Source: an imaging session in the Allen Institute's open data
# Fast visual flow holds down the neurons that answer when it stops

This mouse ran about two kilometres in 72 minutes. It was moving 96% of the time, at a median of 50 cm/s. For 26 minutes its running drove a striped pattern across a screen, so its visual cortex spent that time under very fast, almost unbroken flow. One set of neurons was kept highly active and a larger set was held down. When the flow was interrupted the two changed places, and the faster the flow had been, the more strongly the quiet cells answered. When the 26 minutes ended, an imbalance lingered for a minute or two.

The interruption that excited the cortex most did not make the mouse brake. Freezing the stripes gave the largest average response in primary visual cortex, and the mouse ran on. Tilting them gave a much smaller one, yet the mouse slowed within a fraction of a second and that area then stayed subdued until about three seconds had passed.

## The circuit and the experiment

Primary visual cortex (V1) and its neighbour, the lateromedial area (LM), receive signals about both the visual scene and the animal's own movement. Earlier work found V1 neurons that fire when visual flow suddenly stops during running (Keller and colleagues, 2012). One account says that they compute a prediction error, subtracting visual flow from a motor-based prediction of it (Jordan and Keller, 2020). Another says that they simply prefer slow or still patterns, and that running amplifies them (Muzzu and Saleem, 2021).

In this Allen Institute OpenScope session, 2,140 neurons were imaged together, 1,300 in V1 and 840 in LM, at four depths in each area from about 65 to 400 µm. The mouse was a 103-day-old male with the calcium indicator jGCaMP8s in the cell bodies of excitatory and inhibitory neurons alike. It had no task.

In the coupled period, vertical stripes moved with the running wheel. They were interrupted for 0.35 s by a halt, a grey blank, or a tilt of 45° or 90°, 35 times each. Tilted stripes drifted at a fixed two stripes per second, so a tilt usually slowed the flow as well. In a later replay, prerecorded flow ran regardless of the mouse, with eight interruptions of each kind. Replay was much slower, at a median of 2.4 stripes per second against 6.1. Brief drifting gratings in random directions came before and after the coupled period.

Activity below is the percentage by which fluorescence exceeds a cell's baseline (ΔF/F). Changes are in percentage points, with standard errors across trials.

## Halts excite cells that prefer slow stripes

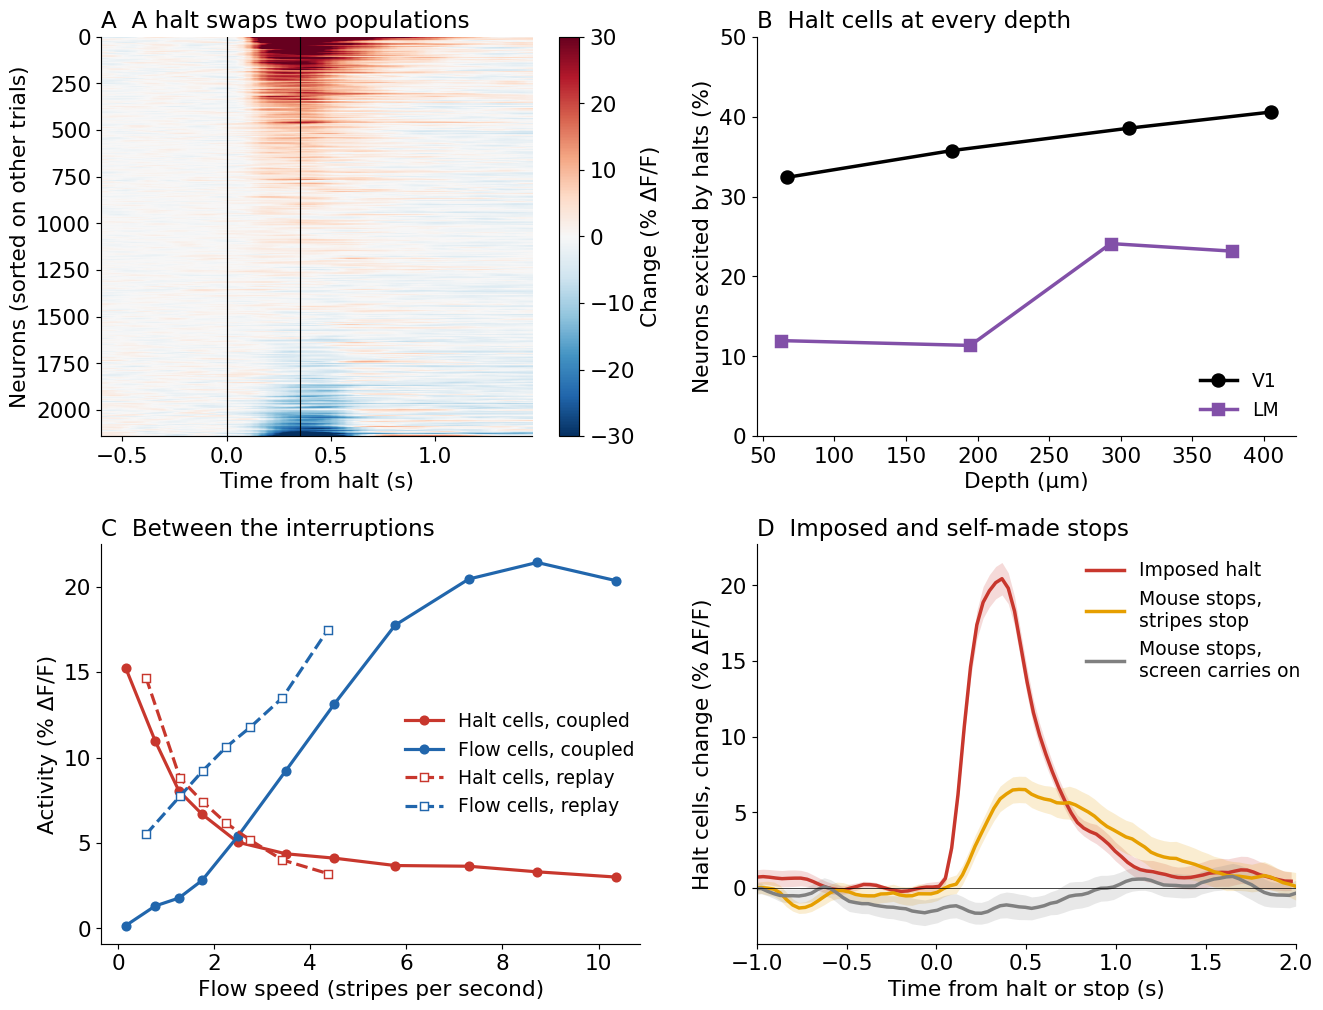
A halt excited 30% of the neurons and suppressed 9%, where chance would give 0.5% each (panel A). I will call these halt cells and flow cells. Halt cells rose by 15 points and reached half their peak at 0.14 s in both areas. They did not habituate, giving 14.2 points on the first ten halts and 14.5 on the last ten.

They were twice as common in V1 as in LM, 37% against 18%. Earlier work places such cells mainly in the superficial layers, but here their share in V1 rose slightly, from 32% in the shallowest plane to 41% in the deepest (B). That plane probably only reaches the top of layer 5.

Between interruptions the two groups had opposite preferences for speed (C). As flow went from under one stripe per second to over five, flow cells climbed from 1% to 20% and halt cells sank from 13% to 3%. Halt cells followed nearly the same curve in replay, when flow had nothing to do with running. Their preference was there before the coupled period began: a still grating appearing out of grey took them to 13%, against 9% for a drifting one and 7% for grey alone.

They also responded when nothing was mismatched. On 32 occasions the mouse all but stopped, bringing the stripes to rest itself, and halt cells rose by 4.2 ± 0.7 points (D). Stops that left the screen unaffected did not excite them. Rapid eye movements, which also disturb motion on the retina, raised them by 1 to 3 points depending on direction.

Halt cells are therefore at least partly visual neurons that prefer slow stripes. That is not the whole explanation, because their behaviour during ordinary changes of speed predicted only a third to a half of their response to an imposed halt. The remainder could reflect surprise. It could also reflect abruptness, since the mouse's own stops were gradual and began from slower running.

## The preceding flow sets the size of the response

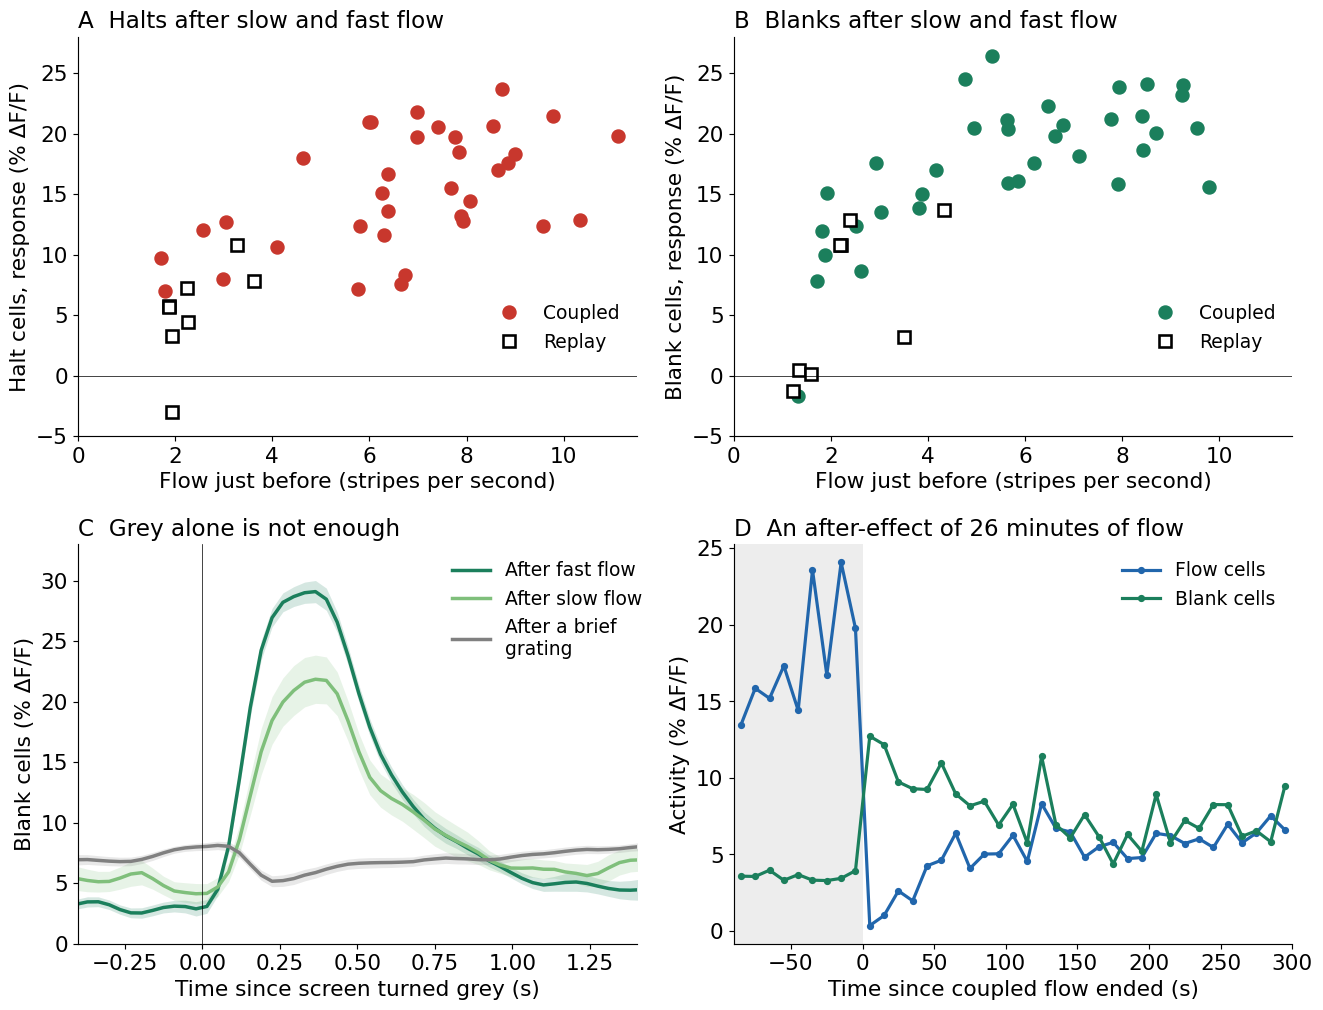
Halt responses were three times larger in the coupled period than in replay, 15.2 against 5.2 points, although the mouse was running equally fast (48 and 47 cm/s). Blanks showed the same ratio, 17.5 against 6.3 points in the cells they excited. This looks like the signature of a violated motor prediction.

However, both responses grew with the speed of the flow just before the interruption (A, B), partly because faster flow had pushed the cells to a lower starting level. Each doubling of flow added roughly 4.5 points for halts and 6 for blanks, and the replay trials lay near the slow end of the same trend. Flow speed accounted for about 60% of each gap. What remained in favour of coupling was 4.2 ± 2.1 points for halts and 4.7 ± 1.8 for blanks. That may be a real contribution of prediction, but it rests on eight replay trials of each kind, which came later in the session and followed minutes of slower flow.

Tilts depended much less on coupling. The 90° tilt gave 16.5 points when coupled and 15.7 in replay. The 45° tilt gave 16.1 and 12.3, a gap that flow speed largely explained. Each tilt tended to recruit cells that responded to that orientation anyway. There was little sign of a general alarm population: 52% of neurons were excited by at least one kind of interruption, but only 2% by all four.

## Cells released from flow overshoot

The blank is revealing because it offers no pattern to respond to. It suppressed 17% of neurons but excited 14%, about half of which were also halt cells. The excited cells, which I will call blank cells, were unusually active with no stimulus. In the short grey pauses elsewhere in the session they sat at 7.6%, twice the level of other neurons. Fast flow pushed them down to 3%.

When fast flow vanished, they shot past their resting level to a peak near 29% (C). Grey itself was not the trigger. When the screen went grey after a grating lasting only a third of a second, the same cells dipped by about one point. Nor did they answer a blank within an unbroken stream of changing gratings. They seem to need a history of sustained flow in one direction.

A slow counterpart appeared when the coupled period ended and brief gratings resumed (D). From 3 to 20 s afterwards, blank cells averaged 12%, against 7% under the same kind of gratings before the coupled period. Flow cells averaged under 1%, against 8% before, although a shifting baseline exaggerates that fall. Sharp calcium transients, a closer proxy for firing, were up by about 60% in blank cells and down by nearly 40% in flow cells. The two groups converged over one to two minutes, and running speed did not explain the recovery. This transition happened only once, so its timing is approximate.

The probable mechanism is adaptation in opposed populations. Cortical neurons are known to become less excitable after prolonged firing. If the pathway driven by fast flow also inhibits the blank and halt cells, then removing the flow would release them just when their opponents are weakest. Inhibition was not measured here, and some of the rebound could be inherited from the retina or thalamus. Still, one process would explain the dependence on speed, the need for sustained flow and the after-effect.

## Running reaches every depth, but the speed signal mostly follows the screen

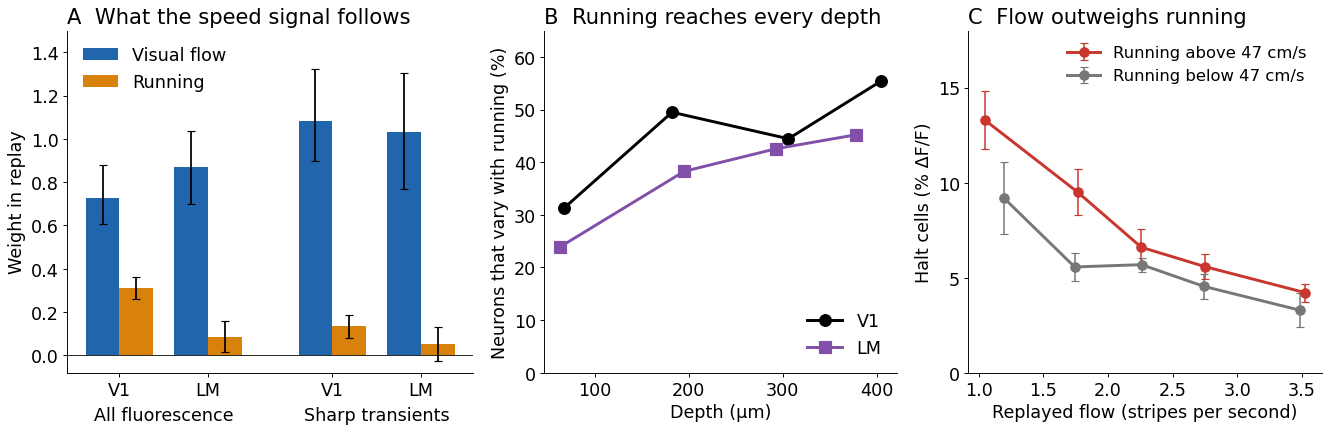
During coupled running, the population carried an accurate speed signal. A weighted sum of its activity tracked the wheel with a correlation of 0.95 on held-out periods, typically to within 4 cm/s. Replay pulled the wheel and the screen apart and showed which of them this signal had been following (A). A weight near one means that it followed that source fully, and the error bars are 95% intervals.

In LM the signal followed the screen, with a weight of 0.87 on flow and 0.09 on running. In V1 it was more mixed, at 0.73 and 0.31. V1's running weight fell to 0.13 when only sharp transients were counted, so the dominance of flow is better established than the size of the running share.

Neither area was ignorant of running. During replay, 46% of V1 neurons and 39% of LM neurons varied with running speed after flow was allowed for, where chance would give 1%. About as many fell as rose, and pupil size did not explain the effect. Such cells were present at every depth (B), making up 31% of the shallowest V1 plane and 55% of the deepest.

One result fits the prediction account. Across neurons, the effects of running and flow tended to have opposite signs (correlation −0.31, where chance reached about −0.17). Halt cells were pushed up by running and down by flow, as a subtracting circuit requires (C). But the two influences were far from balanced. An extra 10 cm/s of running added 0.7 points, while the flow that this running would have produced removed 3.9. Over the slow speeds sampled in replay, vision outweighed movement about sixfold in these cells. Running also added more when the stripes were slow, 0.9 points below two stripes per second against 0.4 above. That is just what would happen if running amplified a visual preference, so this result does not separate the two accounts.

## Tilted stripes make the mouse brake

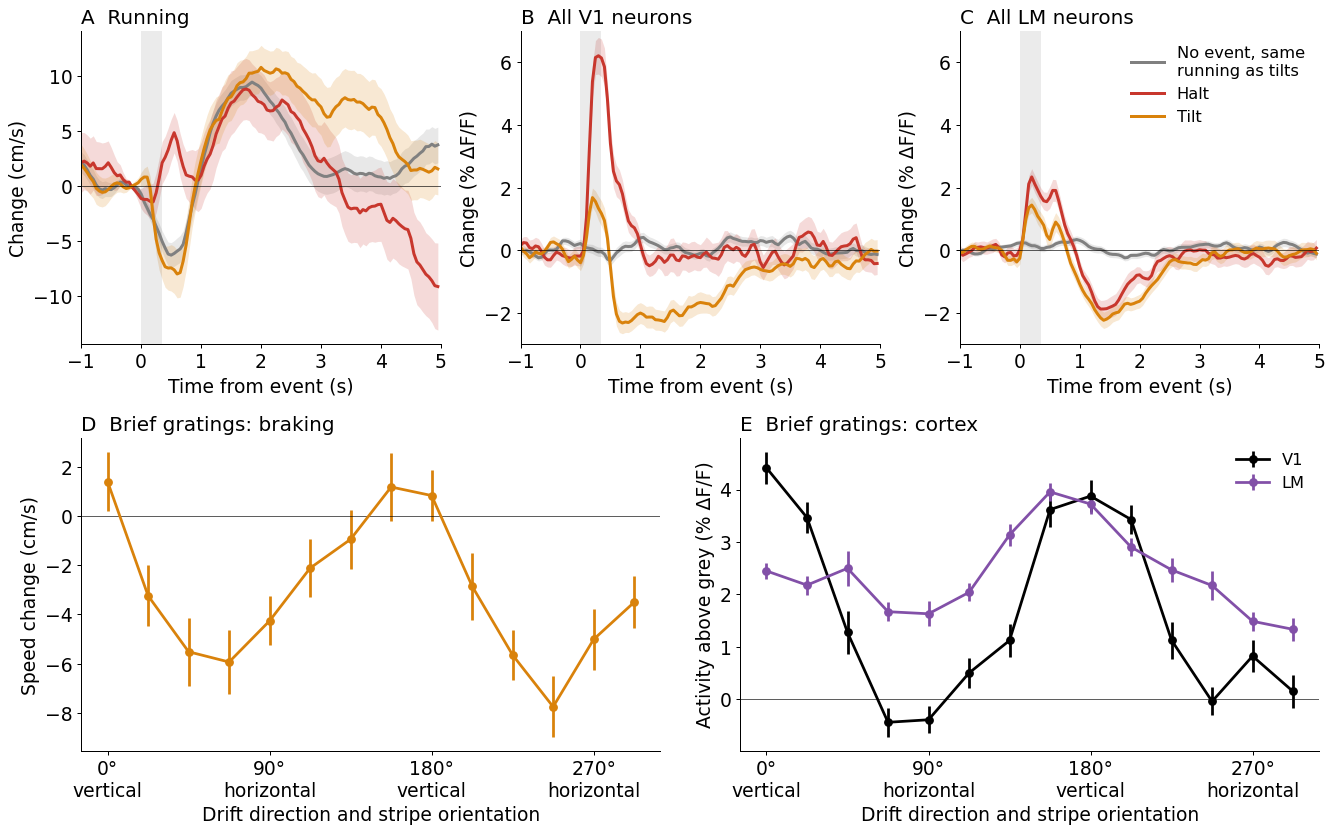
After a tilt the mouse began to slow at about 0.13 s and had lost 8 ± 2 cm/s by half a second (A). A halt excited V1 far more on average (B), yet caused no braking. The mouse instead gained about 5 cm/s. By two seconds it was running faster than before after either event, by 10 ± 2 cm/s for tilts and 8 ± 3 for halts. Blanks in the coupled period also slowed it, by about 6 ± 2 cm/s at half a second.

Braking to a tilt did not require a broken link between action and vision. It occurred in replay too (17 ± 4 cm/s), and even among the brief random gratings, where no orientation was more surprising than another (D). Near-horizontal gratings slowed the mouse by 4.8 ± 0.5 cm/s and near-vertical ones by only 0.5 ± 0.6. This difference was present in the first minutes of the session and again after the coupled period.

My guess is that this is a visual reflex of gait. Vertical stripes sliding sideways resemble the flow of ordinary running, whereas upward or downward motion, or the sudden loss of the scene, might signal a stumble. Calcium signals lag firing, so the timing cannot show whether the route passes through cortex. Whatever the route, the size of the average V1 response was a poor guide to what would check the animal's stride.

## This patch of V1 strongly favours vertical

The cortex had an orientation bias of its own (E). Near-vertical gratings raised average V1 activity 3.8 points above its level on grey. Near-horizontal gratings raised it by 0.1, because the cells they excited were offset by cells they suppressed. Activity on grey was higher before the coupled period than after, but the gap between orientations was 3 to 4 points at both times. Of all V1 neurons, 58% responded reliably more to near-vertical gratings and 16% more to near-horizontal ones. LM was more even, at 35% and 20%.

The V1 curve resembles the braking curve, but slowing did not create it. Nearly all of the difference remained among trials with equivalent running. The bias also preceded that day's 26 minutes of moving vertical stripes. It could come from earlier exposure, from the part of the visual field that this patch represents, or from constant fast running, and one session cannot separate these. It probably helps explain why halts looked so powerful here: a frozen vertical grating drove this piece of cortex about as well as the best drifting ones.

## A brief tilt quiets V1 for seconds, and perhaps LM

A tilt lasted 0.35 s, but its effect lasted until about 3 s (B, C). Between one and two seconds after it, with the ordinary stripes long since restored, average activity was down by 2.0 ± 0.3 points in V1 and 1.8 ± 0.2 in LM. The dip appeared on 57 of 70 trials in V1 and 60 in LM. Sharp calcium transients fell by 12% and 15%.

The mouse's reaction does not explain this. Spontaneous episodes of similar braking and acceleration left activity flat, and the dip persisted on trials without blinks or rapid eye movements. The pupil widened by only 1.4%, and wider pupils did not go with deeper dips. Nor were the responding cells simply tired. V1 neurons excited by the tilt fell by 0.6 points, while the others fell by 2.7.

The two areas behaved differently. V1 dropped as soon as the tilt ended, and showed no such dip after halts. LM sank later, reaching its trough at 1.4 s, and did so after halts as well (1.3 points, against 0.2 in V1). A guess is that V1 undergoes a lasting suppression between orientations, while LM's slower dip follows any abrupt change.

Two cautions apply. The dip was less than half as large in the 16 replay tilts, with no detectable loss of transients. Also, changes in blood volume are known to alter fluorescence on this timescale (Yogesh and colleagues, 2025). Simple dimming should take the same share of light from every cell. In V1 the most active cells lost about four times the share that the quietest did, so its prompt dip is probably mostly neural. In LM they lost only twice the share, and even the quietest cells lost about 2.5% of their light. Much of LM's slow dip could therefore come from blood rather than from reduced firing.

## What this mouse adds

In this one animal, much of what looked like a mismatch signal followed from what the neurons preferred and how fast the scene had been moving. A smaller part is compatible with motor prediction: running and flow pulled cells in opposite directions, and coupling kept a modest advantage after flow speed was allowed for. The missing test is a replay as fast as this mouse's own running. If rebound from sustained flow is the main cause, halts and blanks in such a replay should evoke nearly the full response.

